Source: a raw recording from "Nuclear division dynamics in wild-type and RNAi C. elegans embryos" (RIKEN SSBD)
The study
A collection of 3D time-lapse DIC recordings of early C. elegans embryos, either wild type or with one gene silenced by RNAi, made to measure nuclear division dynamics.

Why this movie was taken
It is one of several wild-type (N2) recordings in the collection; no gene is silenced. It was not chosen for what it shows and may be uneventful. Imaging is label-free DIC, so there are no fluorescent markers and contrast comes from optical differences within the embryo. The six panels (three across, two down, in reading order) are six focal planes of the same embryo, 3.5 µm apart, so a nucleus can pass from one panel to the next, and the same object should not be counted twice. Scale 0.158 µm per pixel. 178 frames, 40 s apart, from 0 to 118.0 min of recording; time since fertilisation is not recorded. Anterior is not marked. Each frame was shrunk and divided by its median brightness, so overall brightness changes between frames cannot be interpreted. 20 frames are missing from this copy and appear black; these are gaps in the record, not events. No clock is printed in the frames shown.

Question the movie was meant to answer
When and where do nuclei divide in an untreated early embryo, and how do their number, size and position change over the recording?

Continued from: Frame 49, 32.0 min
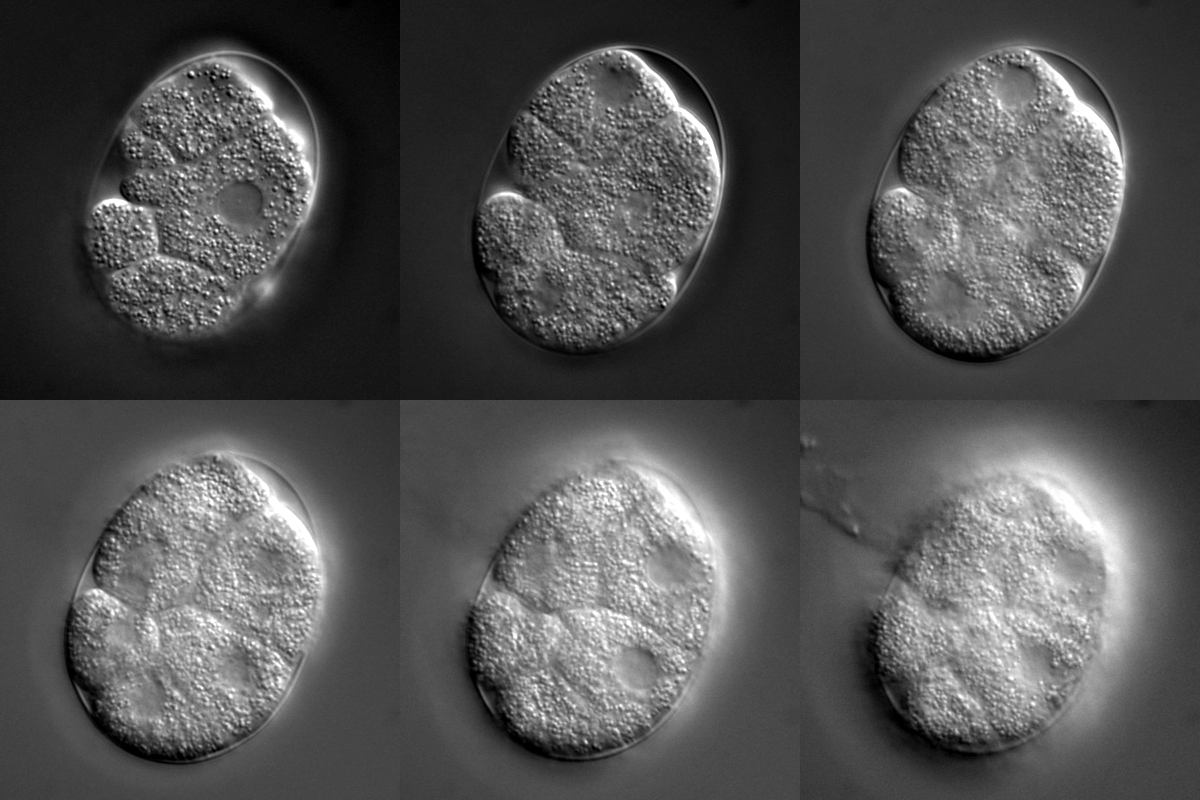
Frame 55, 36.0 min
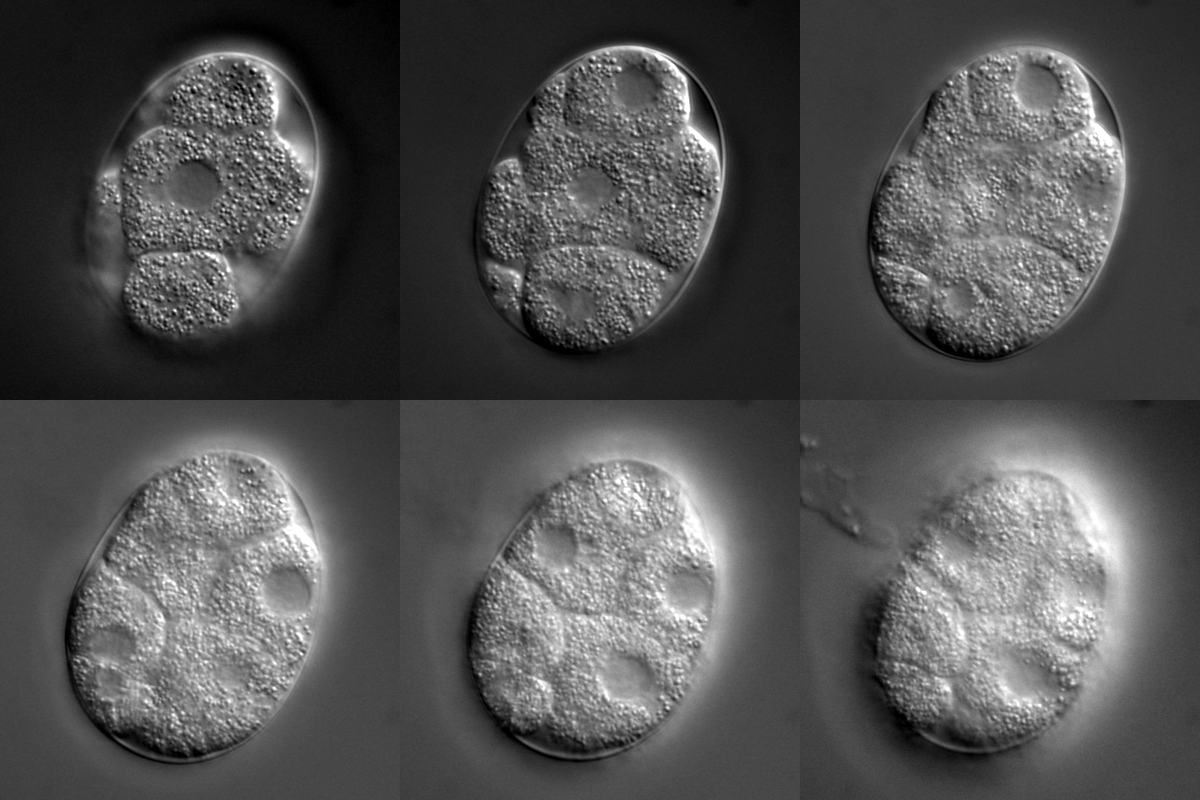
P2 has divided into C and P3, the last founder division needed for the eight-cell stage. At 33.3 min its nucleus has given way to an elongated clear zone; by 34.7 min a boundary separates a large posterior cell (C) from a distinctly smaller one beside E (P3). P2 therefore cleaves about 4 min after EMS, and the unequal daughters fit another polarised, germline-type division. By 36.0 min C has a small re-forming nucleus; P3's is hard to define.

Meanwhile, cells on the first-plane side rearrange. ABpl's nucleus and body shift steadily toward the ventral (E) flank, and E drops out of the first plane. ABal shifts slightly the other way, so a rigid roll in the shell alone does not explain this, although some rolling may contribute. In other work, ABpl crawls ventrally on the left during chiral morphogenesis, which fits.

E's nucleus is now clear and the AB granddaughters' nuclei remain large and intact, so none has yet re-entered mitosis.

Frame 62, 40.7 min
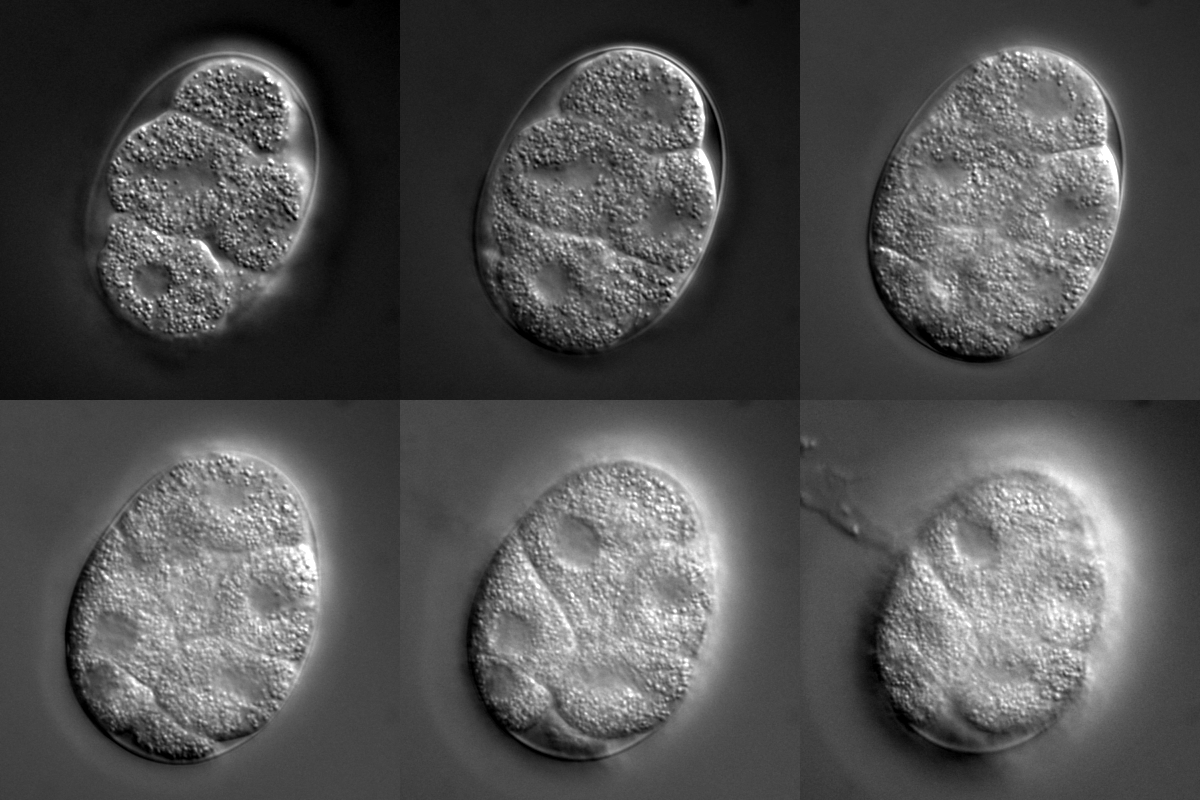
The four AB granddaughters enter mitosis in near-synchrony, while MS, E and C remain in interphase or early prophase. ABpl's nucleus first enlarges, then loses its round outline around 38.7 min and by 40.7 min is a long granule-poor bar across the cell, as expected for a spindle after envelope breakdown, perhaps in early anaphase. The nuclei of ABal, ABpr and the dorsal cell, probably ABar, fade into irregular patches over the same period. This comes roughly 12 min after their birth, much like the previous AB cycle. No furrow is visible, so the embryo still has eight cells.

ABpl and ABar bulge apart with a sharper boundary, probably because mitotic cortices stiffen. ABpl continues ventrally to the shell, covering E, which disappears from the second plane; C shifts the same way. Some rolling may contribute, though ABpr and MS move in opposite directions in the deep planes.

MS's nucleus stays crisp and C's becomes better defined, consistent with continued import; P3's remains unclear.

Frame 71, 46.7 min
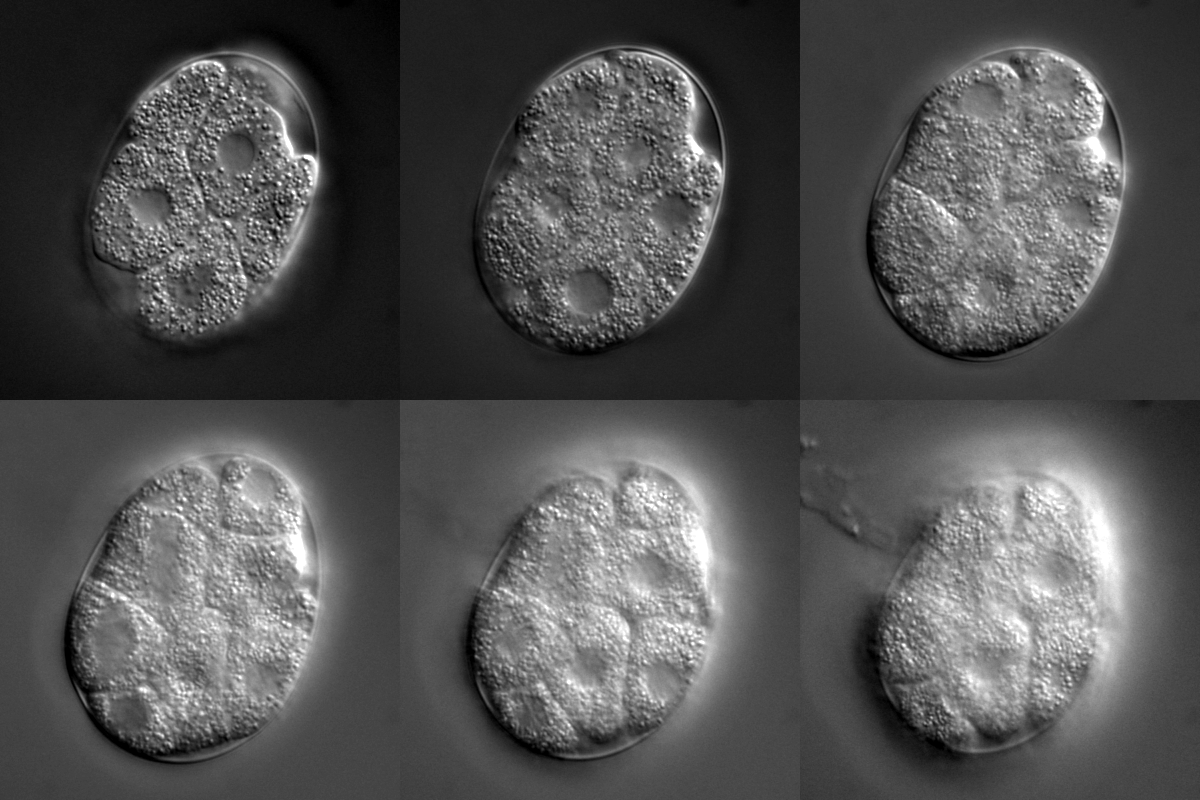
The four AB-lineage cells complete their divisions almost together, taking the embryo to 12 cells, and MS then leads the next mitotic wave. ABpl's spindle zone stretches dorsoventrally at 41.3 min. By 42.7 min its daughters have separated, a cleft splits the anterior ABal pair and ABpr's daughters lie side by side in the deepest planes. The dorsal cell, probably ABar, seems to have divided through depth, since nuclei now lie dorsally in both shallow and deep planes.

By 45.3 min the AB daughters have round, granule-free nuclei that are still enlarging, and the clefts shrink as post-mitotic cortices probably relax and contacts widen. ABpl's ventral daughter spreads posteriorly as C shifts toward the posterior midline.

MS's round nucleus gives way to an elongated clear zone by 46.7 min, indicating envelope breakdown. E's nucleus is large but less sharply bounded, probably late prophase or just after breakdown. C's nucleus stays intact and P3's small nucleus is now distinct. MS and E therefore cycle more slowly than AB cells, with no new furrow in either.

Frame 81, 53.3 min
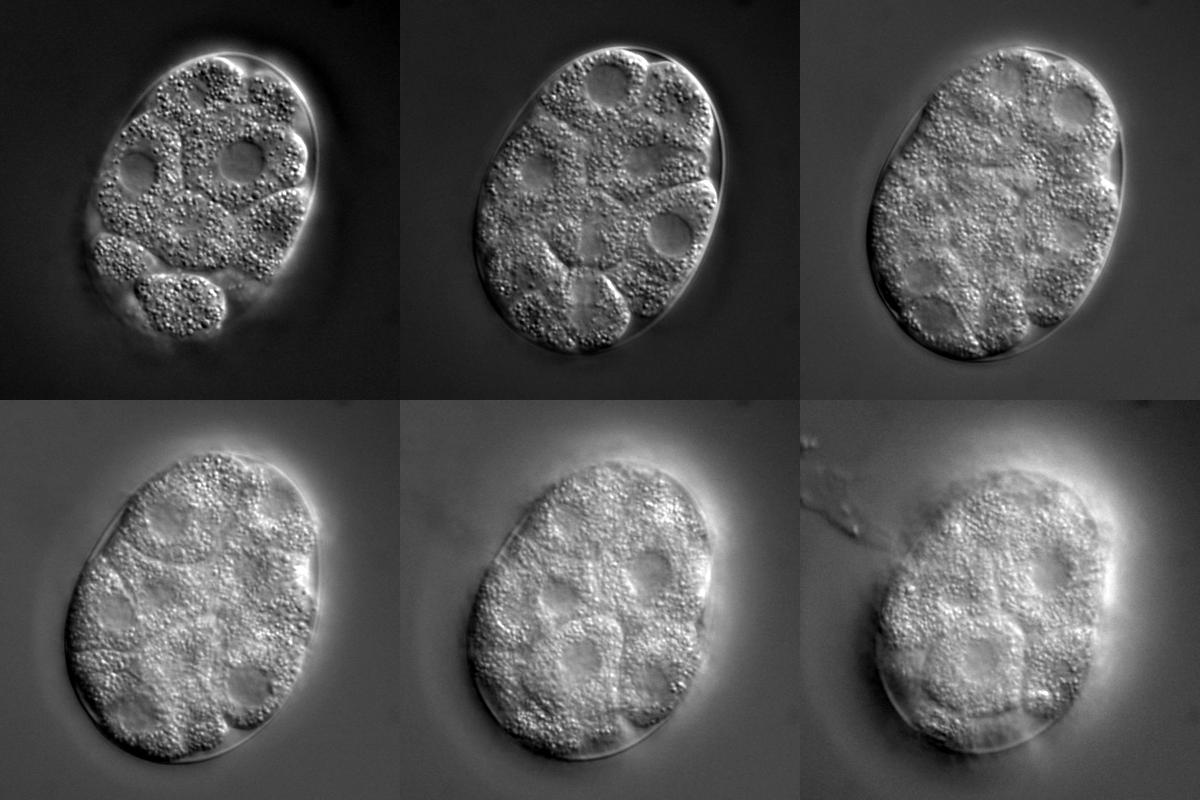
The slower founder lineages now divide in sequence, MS, E, then C, taking the embryo from 12 to 15 cells while the eight AB cells stay in interphase or early prophase. MS cleaves first: by 48.0 min a deep cleft cuts the anterior-ventral flank, and by 50.0 min two rounded daughters there have nuclei. E splits by 50.0 min. Its daughters, Ea and Ep, are the whole gut lineage and in other work internalise at gastrulation onset; no such movement is visible yet.

C's nucleus blurs by 50.0 min, then becomes a long clear bar along the anterior–posterior axis by 51.3–52.0 min, as expected for a spindle. By 53.3 min a constriction separates an anterior daughter, wedged among AB cells, from a rounded posterior one, whose stiff mitotic cortex has probably not relaxed.

P3 keeps a clear nucleus and remains undivided, the latest of this round. AB nuclei stay large and intact about 11 min after cleavage, so their cycle appears to be lengthening slightly.

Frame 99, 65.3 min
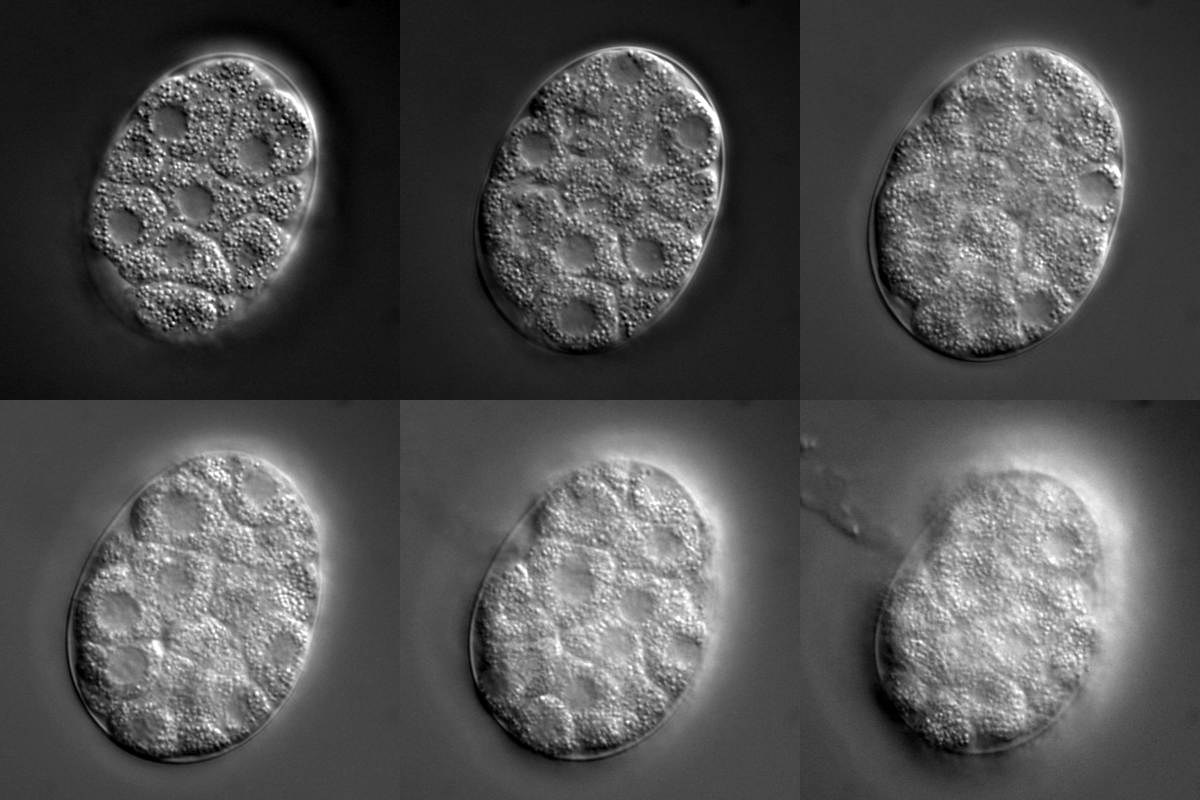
The AB lineage completes another near-synchronous division, from eight cells to probably 16. Their large nuclei are still visible at 55.3 min, become irregular granule-poor patches by 57.3 min as envelopes break down, and give way to elongated cells and clear bars, as expected for spindles, by 59.3 min. Small round nuclei are back by 61.3 min and clearer by 65.3 min, but remain smaller than their parents' were. The previous AB cleavage was near 42 min, so this cycle took about 17–18 min, supporting the lengthening suggested earlier.

Clefts and gaps beneath the shell deepen during mitosis and largely close by 65.3 min, probably as stiff cortices relax and contacts spread. The two C daughters keep their nuclei throughout in the second plane, as do the two E daughters on the ventral flank, so the wave remains lineage-specific.

P3 probably divides near 60 min, as its large clear zone persists to about 58 min and a smaller rounded cell with a smaller nucleus occupies its place by 63 min. Its other daughter cannot be picked out with confidence. The embryo would then have about 24 cells. In other work the E daughters start to ingress at about 26 cells (PMC10081768); here Ea and Ep still lie near the shell.

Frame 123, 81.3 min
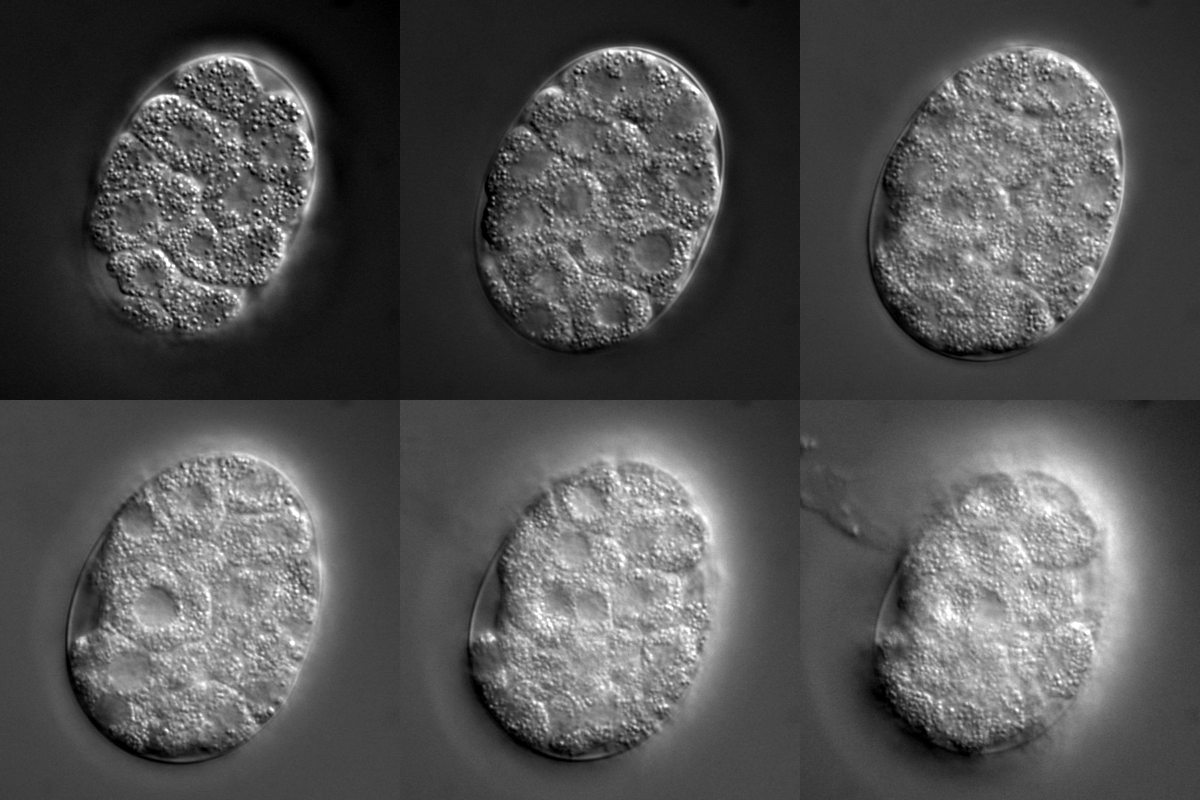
The embryo's lineages continue to divide in turn, and the AB cells now begin their next mitosis. First, the large nuclei of the anterior-ventral cells, probably MS daughters, disappear by 68.0 min as clefts and rounded bulges form there; smaller nuclei follow at 70.7 min. Next, both large posterior nuclei, the probable C daughters, lose their outlines at about 75 min. Their cells round up and cleave near 76 min, and by 78.7 min about four smaller nuclei occupy that region, some 23 min after C itself divided.

AB-lineage nuclei remain round through 77.3 min, then many fade into irregular granule-poor patches between about 79 and 81 min as their cells bulge apart, indicating envelope breakdown. That is about 22–24 min after the last such wave, so the cycle lengthens again. In other work, slower replication and a stronger checkpoint in smaller cells contribute.

The anterior of the two E nuclei, probably Ea and traceable in the fourth plane since E cleaved, stays large and crisp and moves roughly 5 µm inward from the ventral flank, while its sister stays closer to the shell. This fits ingression, which is known to use apical myosin constriction (PMC10081768), but neighbouring divisions could also displace it.

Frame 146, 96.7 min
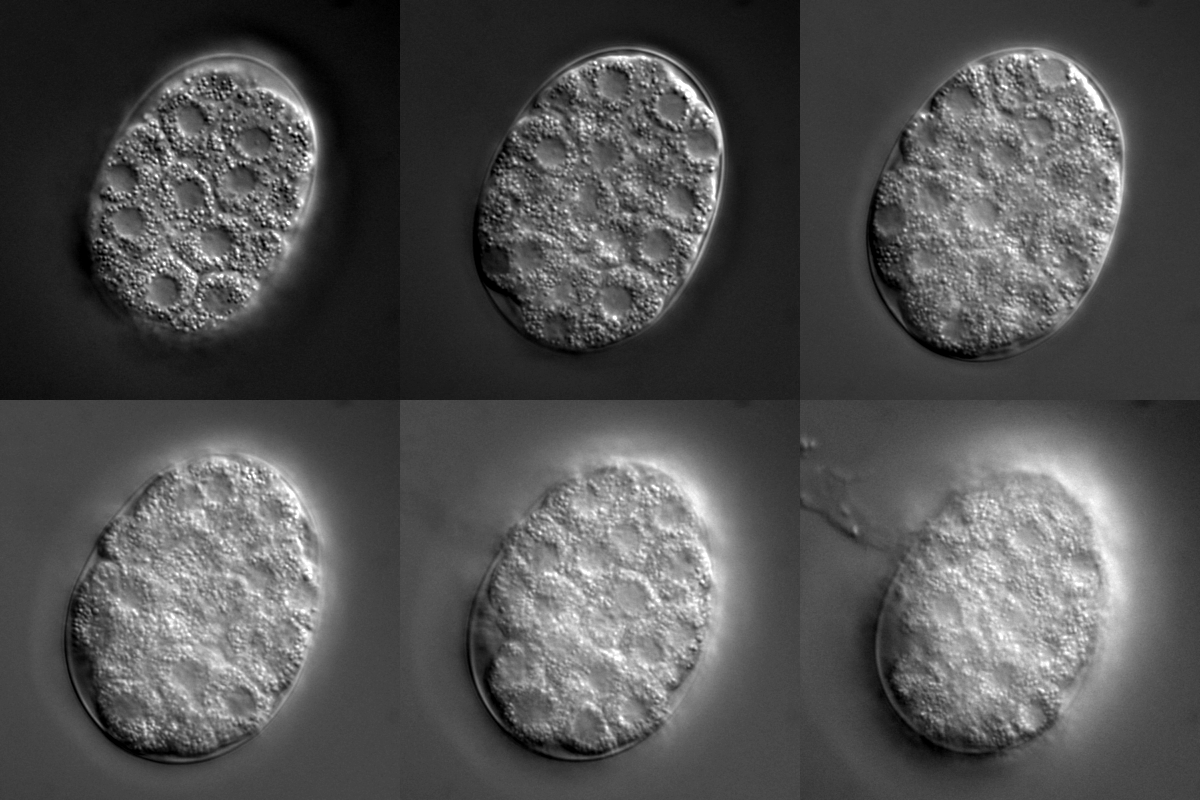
The AB lineage completes its next near-synchronous division, probably reaching 32 cells, and re-enters interphase. Rounded cells and clefts remain at 84.0 min; small, round nuclei are back in the surface planes by 85–86 min and crowd them by 89.3 min, as the cells flatten together. These nuclei become sharper by 96.7 min, as expected from continued import and decondensation, but stay smaller than their parents' were, probably because each cleavage halves the cytoplasm supplying them.

The probable E daughters sit this wave out while ventral neighbours close over them. Between about 81 and 87 min another nucleus travels roughly 9 µm posteriorly along the ventral flank and then stays between Ea and the shell, as expected when an ingressing cell is covered. The E daughters then divide. Ep's nucleus gives way to a long clear zone by 87.3 min, and nuclei lie in both halves by 90.7 min. Ea follows: its nucleus is lost by 87.3 min, its cell is large and round at 91.3 min, and two nuclei lie side by side by 94.0 min. These divisions come about 40–45 min after E cleaved, close to the roughly 42 min known for Ea and Ep, whose long cycle depends on WEE-1.1 (PMC4152275).

At least two probable MS granddaughters lose their nuclei near 91 min. The embryo probably has about 46–51 cells, though not all can be counted.

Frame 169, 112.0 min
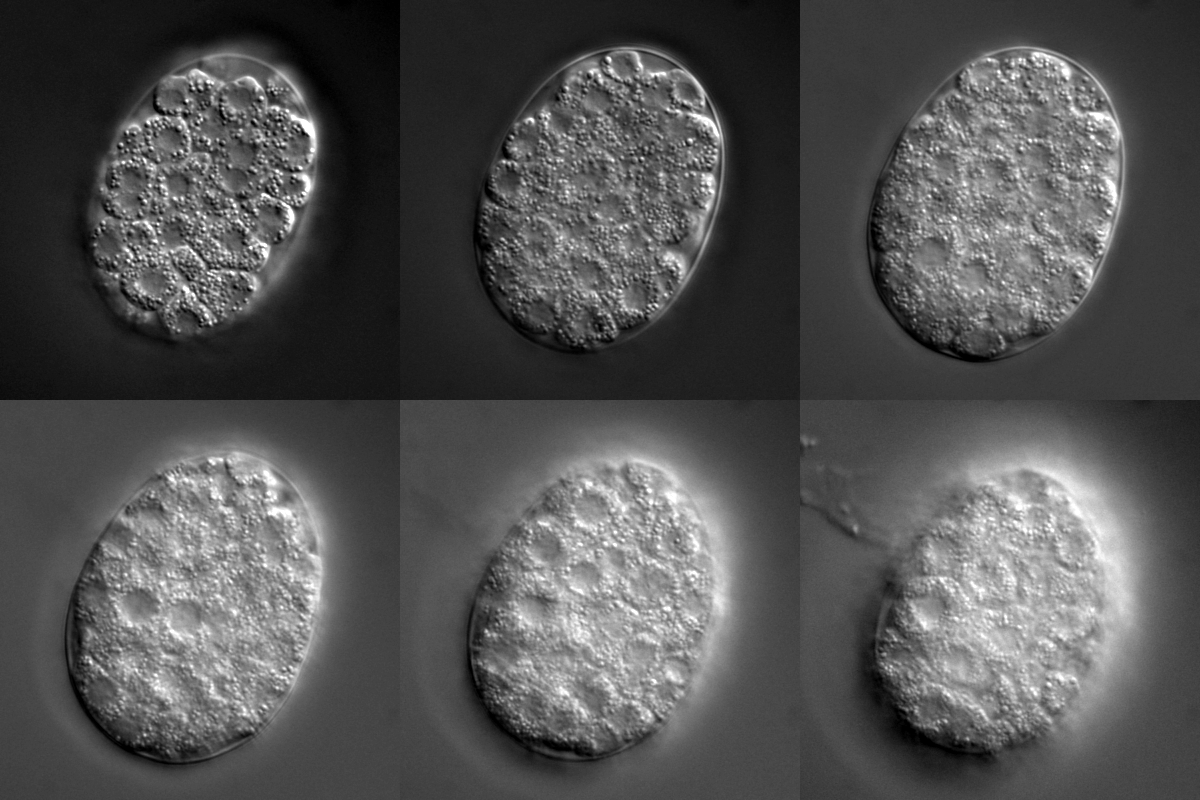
The AB lineage goes through another mitotic wave, probably from 32 towards 64 cells, while some posterior cells divide slightly earlier and the gut precursors stay in interphase. One posterior nucleus, probably C-lineage, is crisp in the second plane to 100.7 min, swells and softens by 102–103 min, and a cleft opens there by 104.7 min. Several smaller, sharply outlined cells lie at that pole by 106.7 min. A neighbouring posterior nucleus in the first plane persists to about that time, so posterior cells are not all in step.

AB nuclei stay round through about 103–104 min, then fade into irregular granule-poor patches by 106.7–109.3 min as envelopes break down. That is about 25–28 min after the previous breakdown, so the cycle lengthens again. By 112 min the surface is scalloped by smaller, rounded cells, many with smooth patches that are probably re-forming nuclei; some may still be finishing division.

Inside, four large nuclei remain distinct through this wave: a pair in the fourth plane, where Ea divided, and a second pair behind it, where Ep divided. They are probably the four E cells, fitting the slower gut-lineage cycle, although some could belong to MS descendants. The embryo probably approaches 80–90 cells, a lineage-based estimate rather than a count.

